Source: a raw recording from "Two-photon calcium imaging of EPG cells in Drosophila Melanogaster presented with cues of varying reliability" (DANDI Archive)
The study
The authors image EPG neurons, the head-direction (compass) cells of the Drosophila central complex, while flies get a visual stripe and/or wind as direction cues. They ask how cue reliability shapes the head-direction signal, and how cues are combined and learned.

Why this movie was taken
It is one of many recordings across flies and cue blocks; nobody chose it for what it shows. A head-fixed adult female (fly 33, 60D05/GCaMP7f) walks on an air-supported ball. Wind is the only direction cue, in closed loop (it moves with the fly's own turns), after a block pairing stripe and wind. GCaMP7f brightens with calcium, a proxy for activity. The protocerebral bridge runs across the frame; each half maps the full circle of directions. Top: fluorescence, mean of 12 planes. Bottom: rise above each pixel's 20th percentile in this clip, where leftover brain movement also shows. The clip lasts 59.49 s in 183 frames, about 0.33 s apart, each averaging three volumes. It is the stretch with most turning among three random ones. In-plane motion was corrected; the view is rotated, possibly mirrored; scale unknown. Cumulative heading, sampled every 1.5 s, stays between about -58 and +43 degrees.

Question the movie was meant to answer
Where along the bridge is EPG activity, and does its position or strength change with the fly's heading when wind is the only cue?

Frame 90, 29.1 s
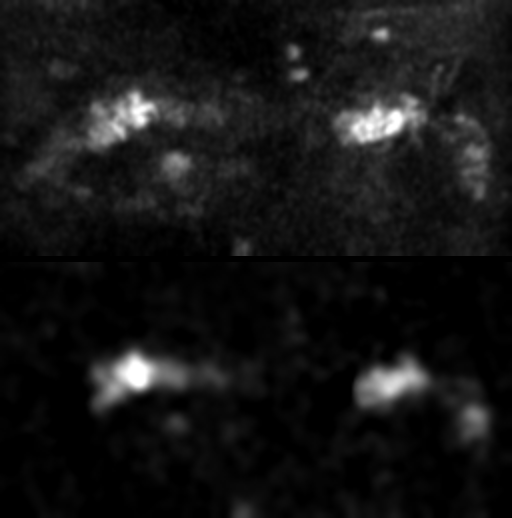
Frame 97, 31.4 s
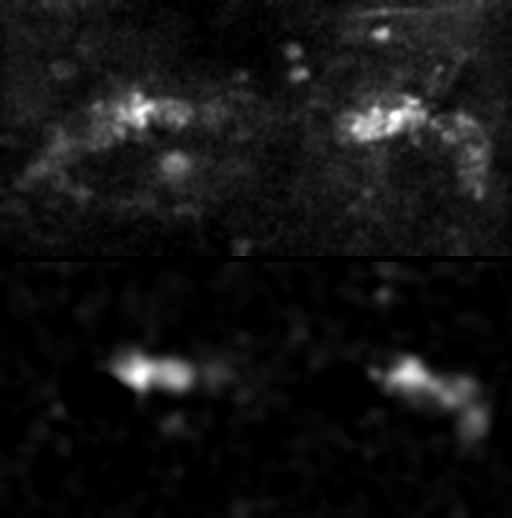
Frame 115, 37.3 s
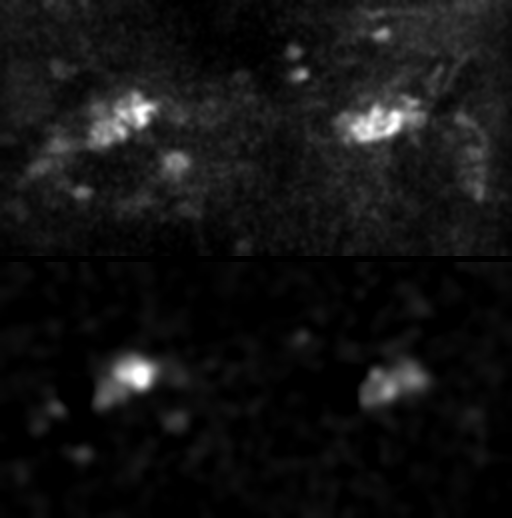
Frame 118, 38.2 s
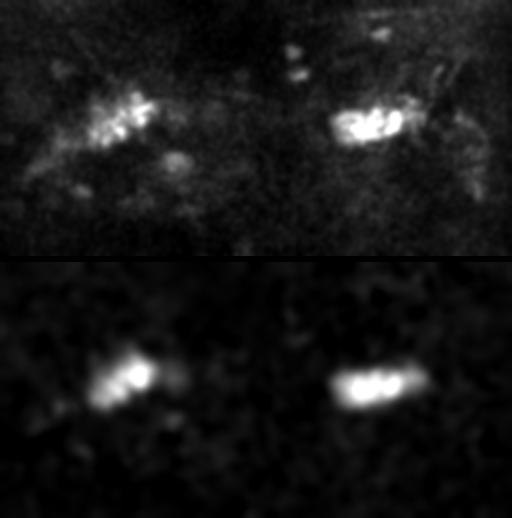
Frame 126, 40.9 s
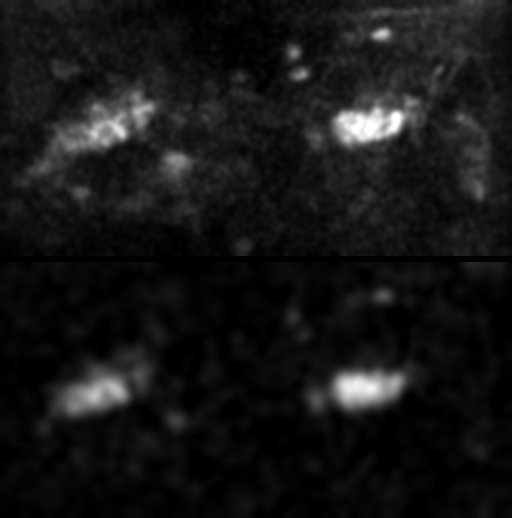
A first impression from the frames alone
The bump overshoots and then relaxes back while heading is constant. Seen: after the turn to about -57 degrees, both copies reach furthest at 30.4-32.0 s. Between 34.0 and 35.6 s one copy loses its midline-side tail and shows weak lateral signal, while the other loses its far-lateral axons and its remaining peak lies nearer the midline. Both changes are in the return direction, yet heading samples stay between -56 and -58 degrees from 30 to 36 s. Inference: the heading estimate may have overshot during the turn and been corrected by the steady wind, or it drifted back toward a more often used part of the ring. The notes read this mainly as loss of width. A period of fixed heading is the rare case in which wind and self-motion are partly separated.

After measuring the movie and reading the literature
Compass signal fades, perhaps slides back, after turning
In one pause after a turn, a fly's compass activity faded and, clearly in only one of its two brain copies, slid slightly backward, which is not enough to show that the compass had overshot and was corrected by the wind.

What the claim needs comes first: full-rate heading, a full-trial baseline and pauses with the wind off. None was available, so overshoot and correction by wind are untested. The evidence is one pause in one fly.

Compass (EPG) neurons carry one bump of activity in each half of the bridge. The fly turned to about -57 degrees near 28.5-30 s and hardly turned again until after 36 s. In 2 of 2 halves the leading flank then lost most of its rise above rest. The trailing flank gained clearly in only 1 of 2.

A turn leaves the trailing flank below resting brightness, so a bump that merely fades also looks as if it returns. I compared fading in place with fading of a pattern from slightly earlier or later. The left half prefers the moved pattern in 4 of 4 resting profiles from 34 s; at 35-36 s fixed fading explains 0.70 against 0.94. The right half prefers it in 1 of 4 until 35 s and 2 of 4 after. During the real return turn at 38-39 s fixed fading fails in both halves, so the test works. Other measures oppose a return: paper-style phase is flat until 35 s, z-scored phase first moves the other way, and right-half fits are poor. I conclude fading plus a probable small backward drift, about 10-20 degrees, seen in one half only. The last second may partly reflect the fly starting to turn back.

Overshoot is not supported. Heading crept on in the turn direction until 33 s, and 0 of the other 7 post-turn pauses returns: 3 drift onward, 1 stays, 3 are inconsistent. Flies 38 and 34 also drift up to 15-20 degrees in long pauses without a large recorded turn before them. Fading is common: 9 of 11 pauses in 4 flies. Its cause, presumably immobility, is inferred.

Could processing have made this? In part. The lower panel subtracts a 20th percentile from a one-minute excerpt that covers little of the ring and clips negatives, which sharpens the trailing edge; I used the upper panel instead, but any baseline from this excerpt is biased and the phase depends on it. Averaging three volumes cannot create a four-second trend. Averaging 12 planes could hide a focus change, which was not tested; in-plane motion and saturation do not explain it.

The source paper calls the bump stable at rest and excludes immobile moments. The nearest paper I opened, PMC9286743, already says a fly's bump holds its place only for seconds. Nothing firm is left as new.

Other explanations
1. Fading alone, with cells or halves decaying unequally: 0.25. For: right half. Against: left half at 35-36 s.
2. Overshoot corrected by steady wind: 0.04. For: sign fits in the left half. Against: no evidence that 31 s was past the right place; heading itself crept from -51 (28.5 s) to -58 (33 s) in the turn direction; 0 of the other 7 post-turn pauses return; no wind-off test.
3. Small return turn between samples: 0.08. The left pattern at 35-36 s matches 37.6 s best, when the fly is already turning back (-56 at 36, -49 at 37.5 s); this can account for the last second but hardly for 33-34.5 s, where samples read -58.
4. Drift toward a more used part of the ring: not testable in one minute; included in the leading mixture.
5. Focus or brain movement: 0.03. In-plane shifts are tiny; z untested. The left lateral tail brightens from 29 s without a match on the right, so a small z effect is possible.
6. Indicator decay: slows loss of the flank just left but cannot raise the trailing flank.

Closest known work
Nearest: PMC9286743 (opened, passages). A ring-attractor model paper stating that a real bump may drift because of connectivity asymmetry and noise, and, citing Kim et al. 2017, that in flies the bump can stay put only for several seconds. Same: drift without turning. Differs: model; no wind, no post-turn return. Left as new: only one fly's single pause, one half clear, which is not a finding.
PMC12321575 (opened, parts): same experiments; says position is stable at rest; pauses after turns not analysed in the parts read.
PMC5440168 (opened, passages): EPG position in darkness follows heading with some drift; in its model bump amplitude depends on velocity input. Differs: no wind, no relaxation at constant heading in the passages read.
PMC10881397 (opened, passages): excludes standing still; no EPG post-turn drift found.
PMC10060160 (abstract only): mouse head-direction drift. PMC10168698 (abstract only): fly brain activity rises with walking.

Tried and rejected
Vector-average phase with nine baselines and normalisations: sizes and sign disagree. Shifted-template fits: improved little or not at all, chose -30 to +3 deg by baseline. Von Mises on a 60 s baseline: left consistent, right unstable. My first reading, that the trailing flank recovers only up to rest and that fading is the main process, was too strong: one left bin exceeds rest and moved patterns beat fixed fading on the left. The first reader's 'weak lateral signal' starts near 29 s, before the supposed return, with no match at the right half's midline end. Drift at constant heading without a preceding recorded large turn is of similar size elsewhere: fly 38 at 3-10.5 s +8 to +15 deg; fly 34 at 0-13.5 s -5 to -20 deg, so such shifts need no overshoot.

